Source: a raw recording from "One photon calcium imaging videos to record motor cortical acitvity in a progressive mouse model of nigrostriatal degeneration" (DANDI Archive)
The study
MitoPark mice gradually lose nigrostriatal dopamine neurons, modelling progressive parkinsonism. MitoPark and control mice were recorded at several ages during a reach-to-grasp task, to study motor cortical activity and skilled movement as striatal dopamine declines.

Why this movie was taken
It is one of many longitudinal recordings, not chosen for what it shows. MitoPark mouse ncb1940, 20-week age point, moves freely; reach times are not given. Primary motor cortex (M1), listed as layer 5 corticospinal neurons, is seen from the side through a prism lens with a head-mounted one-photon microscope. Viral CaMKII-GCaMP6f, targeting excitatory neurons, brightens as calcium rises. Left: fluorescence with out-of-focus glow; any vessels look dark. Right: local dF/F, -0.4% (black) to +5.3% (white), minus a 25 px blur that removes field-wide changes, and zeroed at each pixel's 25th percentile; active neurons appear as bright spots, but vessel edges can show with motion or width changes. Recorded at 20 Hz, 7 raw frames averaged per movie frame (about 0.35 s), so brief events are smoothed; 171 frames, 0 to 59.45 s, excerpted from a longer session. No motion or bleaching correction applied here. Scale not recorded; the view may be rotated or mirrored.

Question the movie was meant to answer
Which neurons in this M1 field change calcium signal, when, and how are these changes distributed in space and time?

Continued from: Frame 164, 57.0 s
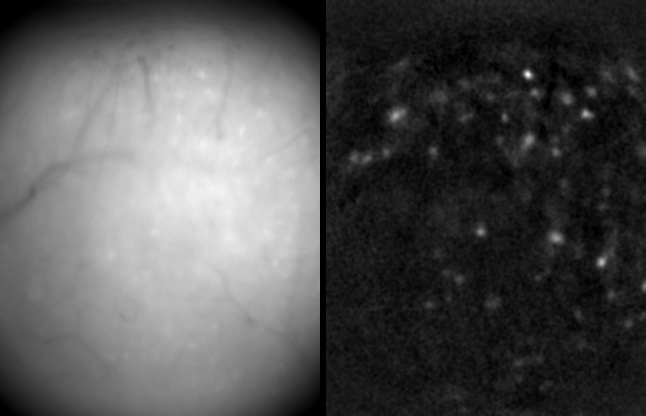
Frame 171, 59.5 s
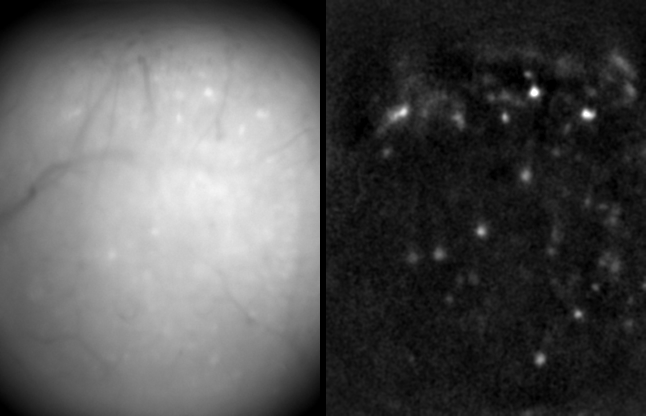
The population closes the minute with a loosely shared upswing. Several vessel-side neurons, weak at 58.1 s, brighten by 58.8 s, as do cells toward the centre, suggesting a common rise in drive. Undivided fluorescence dims by about 1–2% across the whole field at 58.4–58.8 s while vessels stand out dark, so motion, focus or a vascular change may sharpen this apparent synchrony. Cell-specific courses nevertheless diverge. One vessel-side cell is already fading by 59.1 s, consistent with a short burst, while the soma just below the strongest cell of 57.0 s climbs to the field's peak at 59.5 s as that cell dims. Its rise exceeds its surround in the undivided fluorescence. It is probably the neuron bright at 52.8 s, in a second bout.

The neuron near the middle, waning until 58.1 s, rebrightens by 58.8 s and stays active to the end, another bout in a cell that fires repeatedly. Toward the flank, one cell fades by 57.7 s as a touching neighbour surges, then that one fades too. In the far sector, a small group peaks at 57.7 s and wanes; one soma there intensifies by 59.1 s and another joins. Motion may contribute to the elongated signals near the vessels. Without reach times or a matched control, none of this turnover can be attributed to dopamine loss.

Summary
Excitatory M1 neurons, listed as layer 5 corticospinal cells, admit calcium when they spike, and GCaMP6f reports this as slowly decaying brightening. Throughout the minute, a sparse set of cells is active and its membership keeps changing. The opening ensemble declines over about two seconds while a broad, out-of-focus signal swells by about 3% across the centre and flank (1.8–2.1 s); by 4.5 s activity reaches a far sector that was nearly silent at first. Small neighbouring groups sometimes join almost together: a vessel-tip row and central pair (17.8 s), three far-sector cells (24.5–25.5 s) and a central pair (35–36 s). Their members then fall silent separately, so input is probably shared while firing remains cell-specific. Some neurons stay high for many seconds, one centrally from 0 s to about 9 s and another from 36 s into the 40s, probably through continued spiking. The ensemble is largest at 38.5–42 s and thinnest around 46.9–47.6 s. At 49–52 s part of the opening ensemble fires again, and the minute ends in a loosely shared upswing (58.8–59.5 s). Average undivided fluorescence stays within about 2% of baseline, so no strong field-wide burst is hidden by the background subtraction.

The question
The movie answers partly. Scattered, soma-sized sources change one by one or in small local groups, lasting from about a second to many seconds. Activity is densest among the vessels, centre and flank at 0.0 s, but the far sector joins repeatedly (4.5, 25.5, 31.1, 52.8 s). Single cells return in the same place, one vessel-side neuron near 16, 22 and 28 s. Handover between neighbours is clear at 29.0–31.1 s, and separate endings within a pair at 37.1–38.5 s. Spike counts, exact onset order and cell class remain unresolved because of calcium kinetics, averaging and out-of-focus overlap; vessel motion weakens some signals, especially elongated ones. Cell-by-cell turnover also appears in a 20-week control mouse of the dataset, so it is not in itself a sign of dopamine loss. Without reach times or matched groups, neither movement coding nor a dopamine effect can be judged.

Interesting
1. About nine of 21 sources active in the first second return, in matching positions, at 49–52 s; only a few do so at 59.5 s. The match near 50.4 s exceeds that of randomly shifted time courses. A recurring ensemble could reflect a repeated movement or brain state. Confidence is moderate to high for the recurrence, low for the meaning. Test: extract cells over the whole session, count recurrences and align them to video.

2. Neighbours start together but stop separately (17.8–20.6, 35–38.5 s). They may share input but differ in excitability or inhibition. Confidence is moderate, since scattered light can mimic co-activity. Test: two-photon imaging with source separation, then perturbing local interneurons.

3. Some signals stay high for many seconds. Sustained firing is likely; unusual calcium handling is possible, but a control recording also has local signals lasting about 8 s, so long events need not mark disease. Confidence is high for the duration, low for the cause. Test: simultaneous electrophysiology, comparing event durations across ages and with controls.

